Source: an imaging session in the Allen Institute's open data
# Half the inhibitory cells in visual cortex surge when a mouse is at its stillest

The inhibitory neurons of the visual cortex are known to become busy when a mouse runs. In this mouse, half of them also became busy when it did nothing at all. After a few minutes of rest, they rose together for spells of up to a minute, and in the second half of the session another quarter of the population dimmed as they did so. The cells kept reporting what was on the screen throughout. These spells, called surges here, were the largest shared source of variability in the resting circuit, and a cell's behaviour during running said little about whether it would join them.

Running had its own surprise. It made the inhibitory population sustain a larger response to a faint pattern than to a bold one. All of this comes from one hour in one animal.

## The circuit and the experiment

Inhibitory neurons are a minority in the cortex, but they control when and where the excitatory majority can fire. Other work has sorted them into families. Parvalbumin (PV) cells inhibit the cell bodies of excitatory neurons, and somatostatin (SST) cells inhibit their dendrites. VIP cells mainly inhibit SST cells, which inhibit them in return. Neurogliaform cells, common in the outermost layer, spread a slower inhibition.

This four-month-old female made the calcium indicator jGCaMP8s in inhibitory neurons of all families. A two-photon microscope followed 473 of them in primary visual cortex, about eleven times a second. They lay at eight depths from 35 to 305 µm in a column 400 µm wide, reaching from layer 1 to roughly the bottom of layer 2/3. The families were not labelled separately, so every family name attached to a group below is a guess. Activity is given as percentage change in fluorescence (ΔF/F), and differences in it as points.

The mouse was head-fixed on a disc, with no task and no reward. It saw 1,094 drifting striped patterns, or gratings, each shown for two seconds with a one-second gap. They moved in eight directions. In some blocks their contrast varied from 5% (faint) to 80% (bold, or strong), and in others their drift rate varied from 1 to 15 cycles per second (Hz). A six-minute pause, presumably a grey screen, divided the hour. The logged grating times ran 20 seconds early and were realigned to the cells' responses. The order of the grating settings was also inferred from those responses.

The mouse ran for 13% of the time, typically at 43 cm/s, almost entirely in five episodes. That left long stretches of rest.

## At rest, two groups of cells trade places

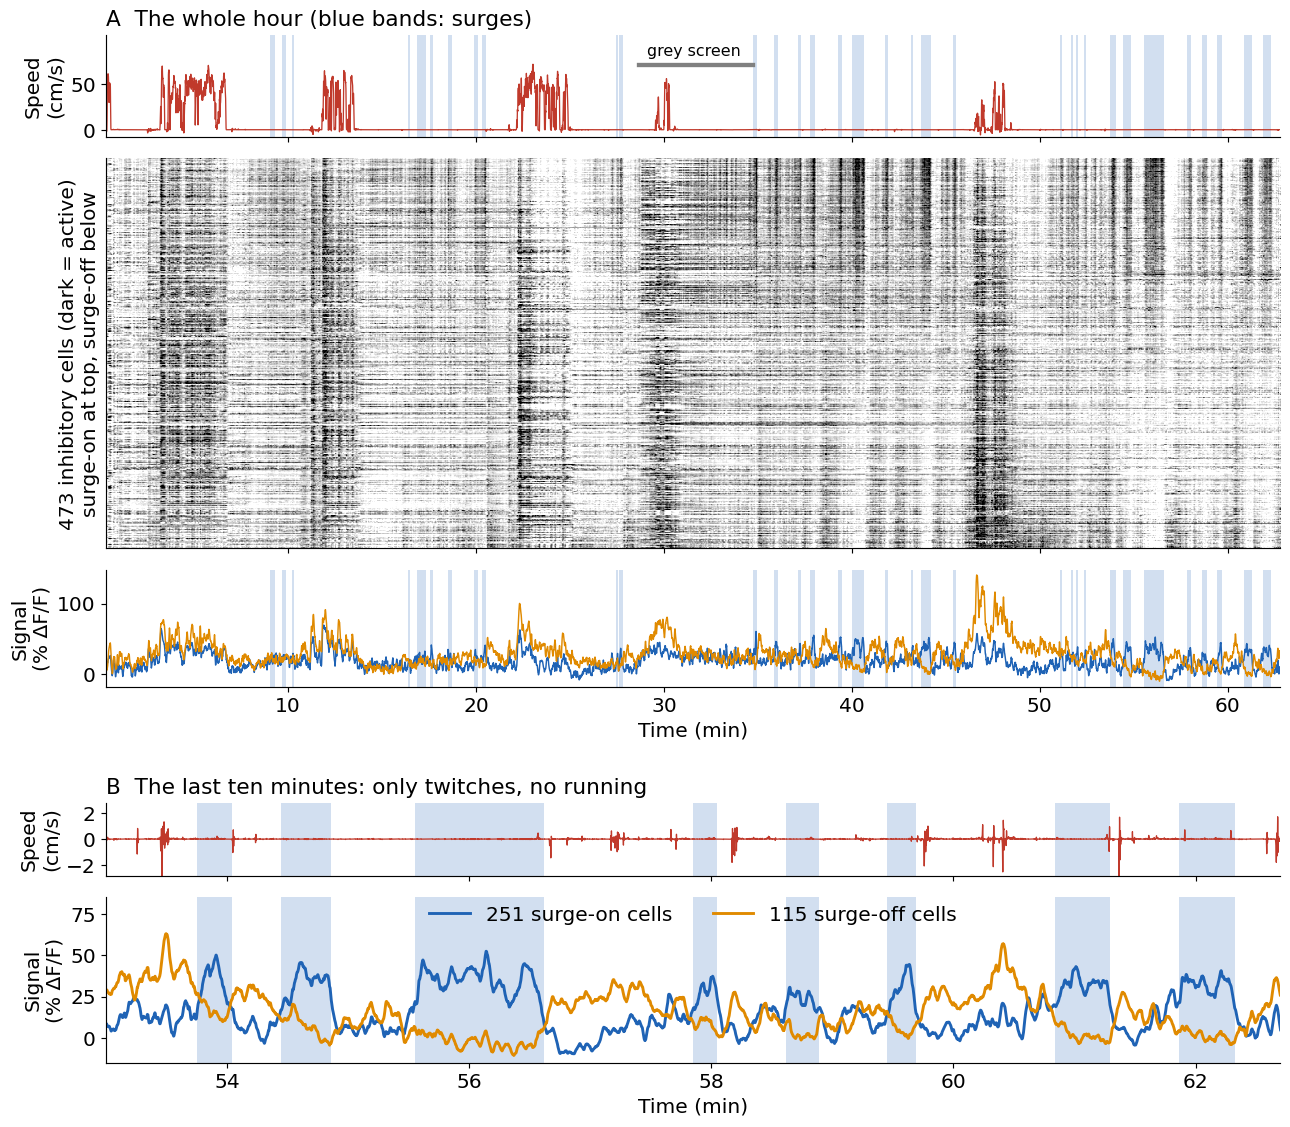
The resting circuit went through 33 surges of six seconds or more, though the count depends on where the line is drawn in a graded signal. Their median length was 12 seconds, and the longest lasted 64. They filled 13% of resting time during gratings in the first half of the session and 26% in the second, when they began a median of 66 seconds apart.

During a surge, 251 cells (53%) were reliably more active and 115 (24%) were less active, each judged against surges detected in other cells. In the second half, the typical surge-on cell gained 18 points and the typical surge-off cell lost 15. The pattern across cells correlated at 0.70 between halves, but the early surges were one-sided: surge-on cells gained about 12 points while surge-off cells barely moved. Averaged over all cells, a surge added 6 points, against 29 for running.

This pattern accounted for 23% of the resting trial-to-trial variation left after the gratings' effects were removed, against 2% expected by chance. It spanned the column. Two separate sets of imaging depths gave nearly the same time course (correlation 0.98). Pairs within a group fluctuated together, with correlations of 0.31 to 0.35, and pairs from opposite groups moved against each other at −0.11, partly because the groups were defined by these fluctuations. Distance mattered little: the average correlation fell only from 0.15 between neighbours to 0.11 between cells more than 300 µm apart.

Stray light and tissue movement explain this poorly. The surrounding mesh of fibres brightened by 3 to 4% around both groups. Yet the raw signal of surge-on cells rose by 8%, and that of surge-off cells fell by 4%. A shift in focus could brighten some cells and dim others, but the slow focus drift of 7 to 14 µm over the hour barely predicted which cells went which way (correlation −0.15).

The likely cause is a signal that reaches the whole column and that different cell types read with opposite signs. Inhibition of one group by the other could sharpen the split. Surge-on cells were commonest at 250 to 270 µm, where they made up 67% of cells, against 39% at 75 to 115 µm. They were also slightly larger than the rest, 14.4 against 12.8 µm across. Both features would suit PV cells, though a group this big must include other families.

## Surges look like drowsiness, but the cells keep seeing

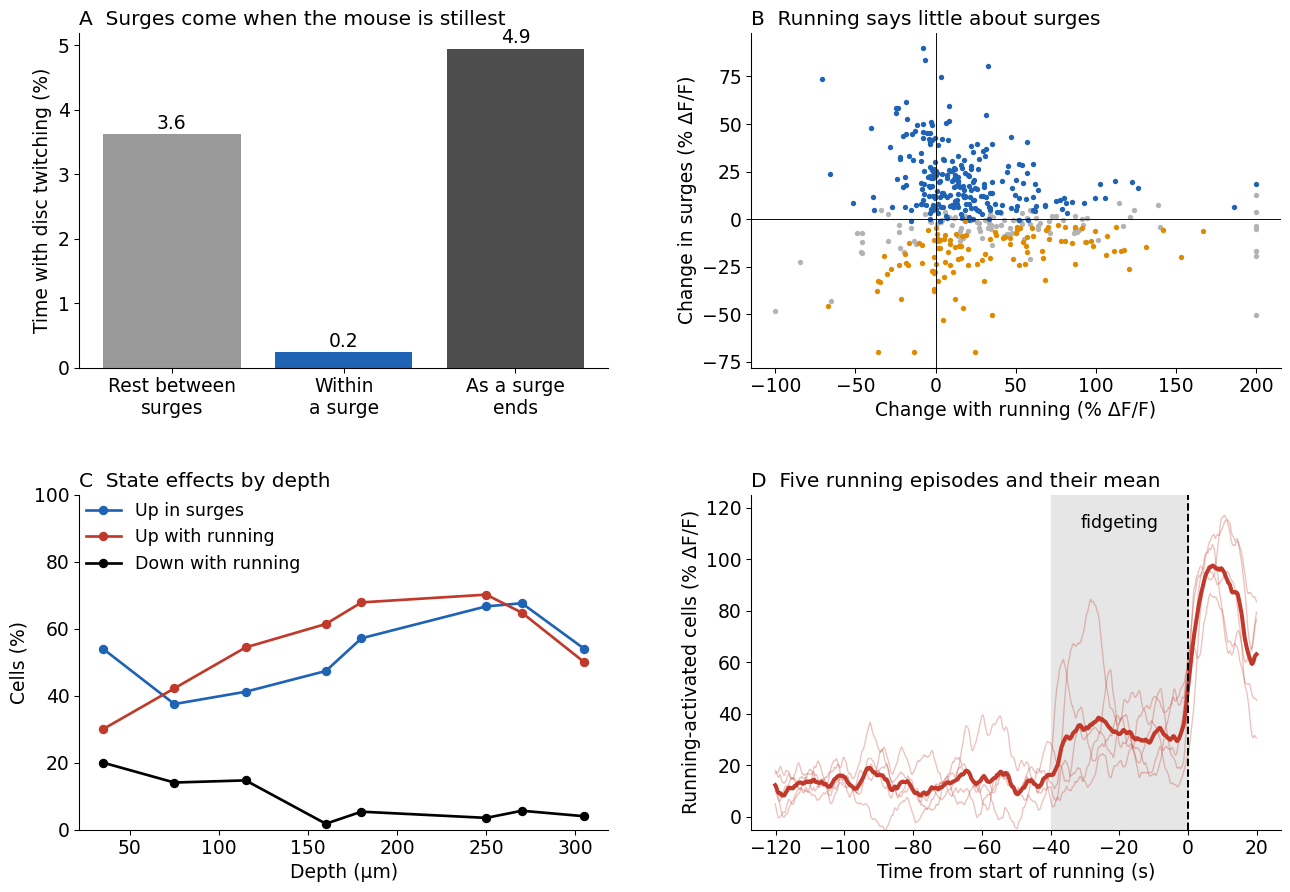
The disc gives independent evidence about what a surge is. Between surges, the resting mouse jiggled it slightly for 3.6% of the time. Within surges, until their last two seconds, that fell to 0.2% (panel A), lower than in any of 1,000 time-shifted comparisons. No surge began in the 140 seconds after a run, although more than a fifth of resting time fell that soon after one. Twitching returned as surges ended. Still, only 15 of the 33 endings came with a twitch, so the circuit could leave the state without any detectable movement.

Vision carried on. A grating's direction could be read from the population on 91% of held-out trials during surges and 86% between them, where guessing gives 12.5%. Drift rate was read correctly on 74% of trials in both states. Surge-on cells even gave a larger response to a slow, bold grating during surges, 12 points against 6, although that rests on 25 surge trials and is marginal. The eye viewing the screen was evidently not shut.

The best guess is that surges are dips into drowsiness or light sleep, as arousal signals such as noradrenaline and acetylcholine ebb. Other work shows that head-fixed mice often sleep with their eyes open (Turner and colleagues, eLife, 2020). Noradrenaline is also known to rise and fall about once every 50 seconds in sleeping mice. Surges had a similar typical spacing but kept no steady beat, coming anywhere from under half a minute to nearly six minutes apart.

Neither pupil nor brain waves were available to test this. Fast, second-to-second synchrony among surge-on cells rose only slightly in surges, from 0.22 to 0.25, less than a switch to strong slow waves might suggest. Whether the state needs the gratings is also open. No clear surge occurred during the six-minute pause, but a run left only about two minutes of it in which one would be expected.

## Running recruits many of the same cells

Running raised activity in 263 cells (56%), by a median of 45 points, and lowered it in 41 (9%), by 25 points. Of the activated cells, 82% rose in all five episodes, including the one with no gratings on the screen. The effect depended on depth (panel C). Running activated 30% of cells at 35 µm, 70% at 250 µm and 50% at 305 µm. The cells it suppressed were mostly superficial, with 29 of the 41 lying at 115 µm or above.

If surges and running were the two ends of one arousal scale, cells that rise in one should fall in the other. They did so only weakly (rank correlation −0.18; panel B, with surge-on cells in blue and surge-off cells in orange). Running activated 52% of surge-on cells and 49% of surge-off cells, although it activated only 28% of the 60 cells that surged most. In all, 130 cells were least active in ordinary rest and more active both in the deepest stillness and at a run. That is over a quarter of the population, and about the number expected if the two effects were unrelated.

A study of genetically identified interneurons in this area found that PV cells favour the least aroused, synchronized state and VIP cells favour running, with ordinary rest lying in between (Bugeon and colleagues, Nature, 2022). The cells here that rise at both extremes do not fit that simple ordering. One possibility is that they have two sources of drive: arousal-related input during running, and local excitation or release from other interneurons during surges. The earlier comparison concerned averages of cell types and was made on a grey screen, which could also account for the difference.

## Mouse and circuit stir half a minute before a run

None of the five running episodes came out of nowhere. The mouse began fidgeting 17 to 40 seconds beforehand, and the running-activated cells moved to an intermediate level over the same period (panel D). They reached their peak only once running began.

Fidgeting itself explains part of this early rise. In three episodes the cells jumped with the first burst of movement and then sagged, and in only two did they climb steadily towards the run. But even in the motionless moments of the last 30 seconds, they averaged 14 points above their level one to two and a half minutes earlier. The rise ranged from 2 to 29 points, and in three of the five episodes it exceeded 99% of comparable stretches of rest. The largest came just after the gratings stopped for the pause, so the change of screen may have contributed.

The mouse probably becomes aroused well before it runs, and these cells follow that state. Nothing here shows that they anticipate the run. Five episodes are few, and movements of the face or whiskers would not have registered on the disc.

## Running turns inhibitory cells towards faint patterns

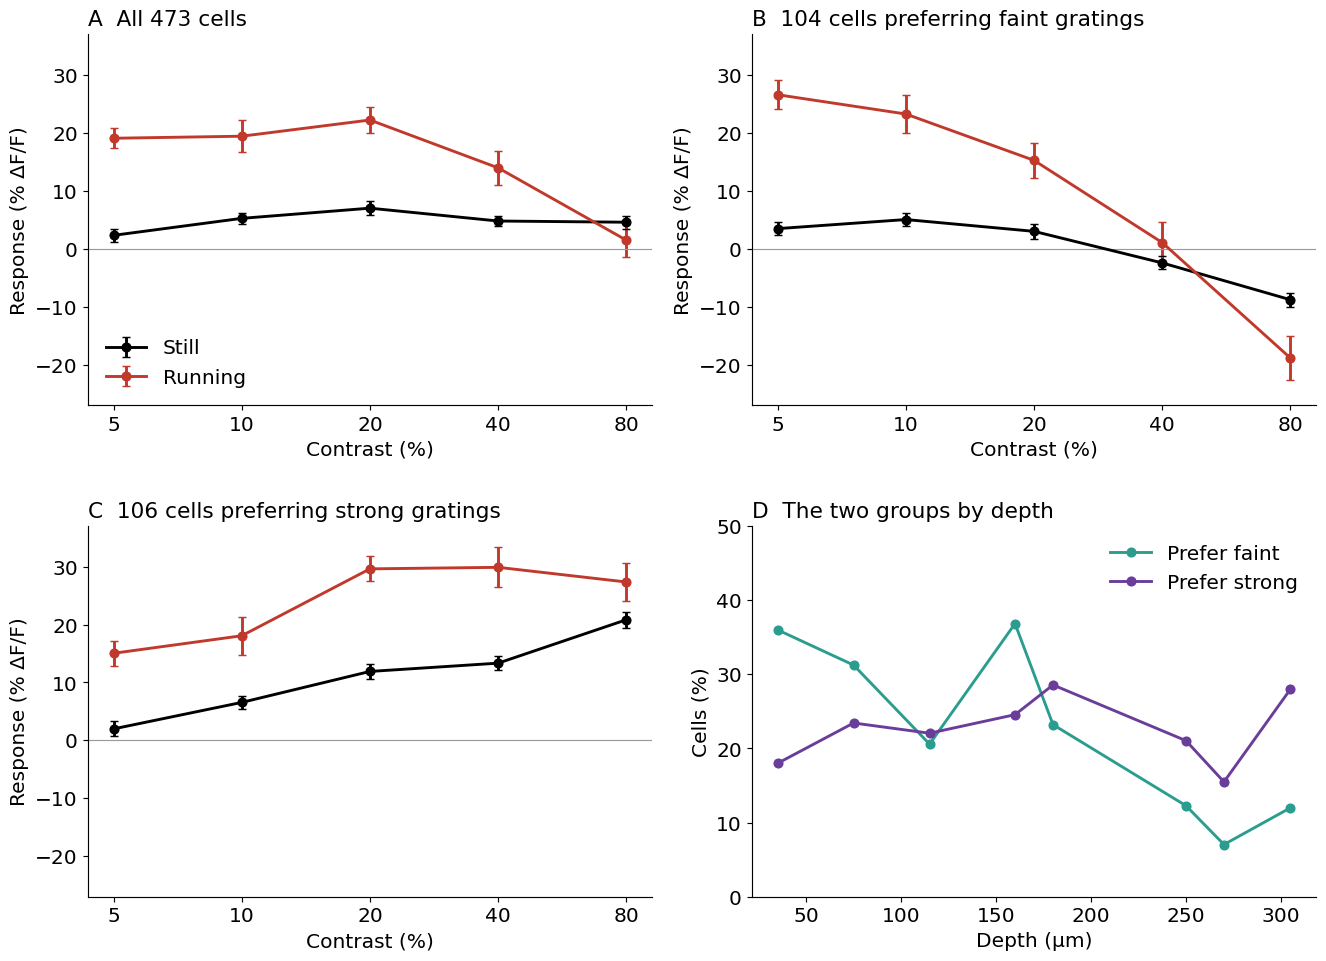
In the still mouse, the population's sustained response, measured from 0.75 to 2 seconds into a grating, changed little with contrast. It was 2 points at 5% contrast, 7 at 20% and 5 at 80%. The onset changed more. Bold gratings set off a brief burst that faint ones lacked, and the response reached half its peak in about 0.15 seconds at the highest contrast and 0.8 seconds at the lowest.

The flat sustained average hid two opposed groups. One, of 106 cells, responded more to bold than to faint gratings and was spread through all depths. The other, of 104 cells, responded more to faint gratings and was pushed below baseline by bold ones. These cells made up 31% of the population down to 160 µm but only 10% at 250 µm and below. Contrast preference held between the two halves of the session (rank correlation 0.65).

Running, sampled on 16 to 25 trials per contrast, tipped the balance. The population's sustained response to 5% contrast grew from 2 to 19 points, while its response to 80% contrast was just 1.5 points. The number of cells reliably preferring faint gratings rose from 104 to 246, and the number preferring bold ones halved to 53. The faint-preferring group, identified at rest, now swung from 27 points above baseline at the lowest contrast to 19 below it at the highest. The reversal appeared in both contrast blocks and survived allowing for running speed, acceleration and stray light.

It took time to develop. In the first half second, the running mouse's cells still responded more to the boldest grating than to the faintest, about 14 points against 5. The response to the bold grating then collapsed while the response to the faint one kept growing.

The near-zero sustained response to bold gratings should not be taken literally, partly because faint gratings on preceding trials raised the level from which it was measured. In a block containing only bold gratings, the same stimulus evoked 15 points on nine running trials. The reversal itself does not depend on that baseline. In the contrast blocks, absolute activity during running was 58% ΔF/F with the faintest gratings and 45% with the boldest. At rest it was 22% and 25%.

In mice with labelled cell types, VIP cells prefer low contrast, especially during running, and SST cells prefer high contrast (Millman and colleagues, eLife, 2020). The superficial, faint-preferring cells here probably include VIP cells, and the bold-preferring cells probably include the SST cells that shut them down. What this session adds is the reach of the effect, which extends to half of the recorded inhibitory cells, far more than the VIP family's usual share. A plausible mechanism is that VIP cells release the local network from SST inhibition when input is weak, and other interneurons follow the resulting excitation. More inhibitory activity need not mean a quieter cortex.

## Fast motion drives a small, separate set of cells

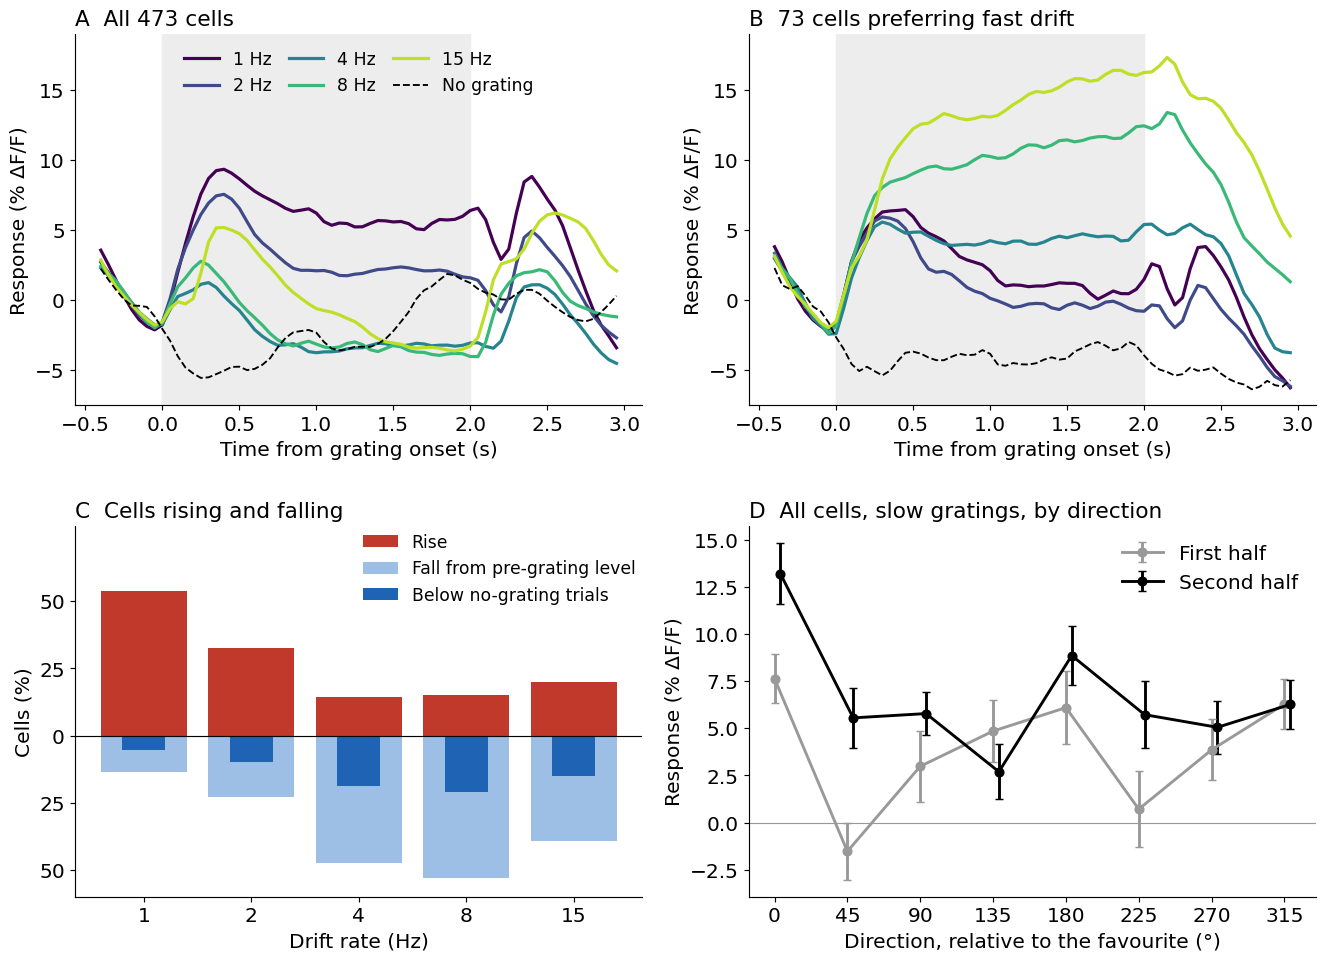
In the still mouse, a bold grating drifting at 1 Hz raised sustained activity in 54% of cells and lowered it in 14%. At 8 Hz the proportions were reversed, with 15% rising and 53% falling. In all, 87% of cells responded more at 1 Hz than at 4 to 8 Hz.

Much of that fall is not active suppression. Many cells gave a burst when a grating vanished, 36% of them after 1 Hz and 75% after 15 Hz, and this burst was still fading when the next grating began. On the few trials in these blocks when no grating appeared, the population average fell just as far. Compared with all the session's no-grating trials, 21% of cells were reliably suppressed at 8 Hz. For most of the population, then, fast motion mainly fails to sustain a response.

A group of 73 cells (15%) did the opposite. They gained only 1 point at 1 Hz, but 11 points at 8 Hz and 15 points at 15 Hz, and they kept climbing while the grating lasted. The preference was stable. Of the cells identified this way in the first half, 81% still preferred fast drift in the second, against 19% of other cells.

Layer 1 stood apart at the highest rate. At 35 µm, 15 Hz gratings lowered activity in only 3 of 50 cells, compared with 43% of deeper cells, whereas 8 Hz lowered it at both levels (42% and 54%).

Most of these interneurons probably inherit their taste for slow motion from the upper-layer excitatory cells around them. The fast group may draw on a different input, perhaps from the thalamus or from higher visual areas, both of which send fibres to layer 1. It could supply some of the suppression seen in its neighbours, but no connection was measured.

## Slow motion along one axis recruits extra inhibitory activity

Three quarters of the cells (359) distinguished among the directions of slow gratings, and their preferences did not cancel out. One direction evoked an average of 11 points across the population, against 5 for the other seven. It led in both halves of the session, though only narrowly in the first (panel D). The opposite direction came second at 8 points, and the gap between the two was uncertain. The firm bias is therefore for one axis of motion, or one orientation of the stripes.

The leading direction was the favourite of 52% of the tuned cells. That count overstates their agreement, because cells that fluctuate together also share accidental favourites. Across all cells, 48% picked this direction, while shuffled trials typically produced a winner with 30%, a difference that only just exceeds chance. The average response is the firmer evidence.

If the directions were stored in the usual order, the axis is horizontal and the favourite is front-to-back motion, which a mouse sees when it moves forward. Millman and colleagues found a front-to-back bias at low contrast in VIP cells and, weakly, in upper-layer excitatory cells, whereas SST cells had varied preferences. Here the bias appeared in a motionless animal viewing moderate to bold gratings and was not detectable for faint gratings at rest, so it may be a different effect. It could reflect a standing bias in the input that these cells pool.

## What this adds up to

In this mouse, the identity of the active inhibitory cells changed along with the overall amount of their activity. Faint and bold patterns, slow and fast motion, running and deep rest each drew on a different but overlapping set. Rest itself held at least two arrangements of the circuit, which alternated while the stimuli went on unchanged. Whether surges are sleep, and which families take each side, would be settled by recording pupil and brain waves alongside cells of known molecular type.

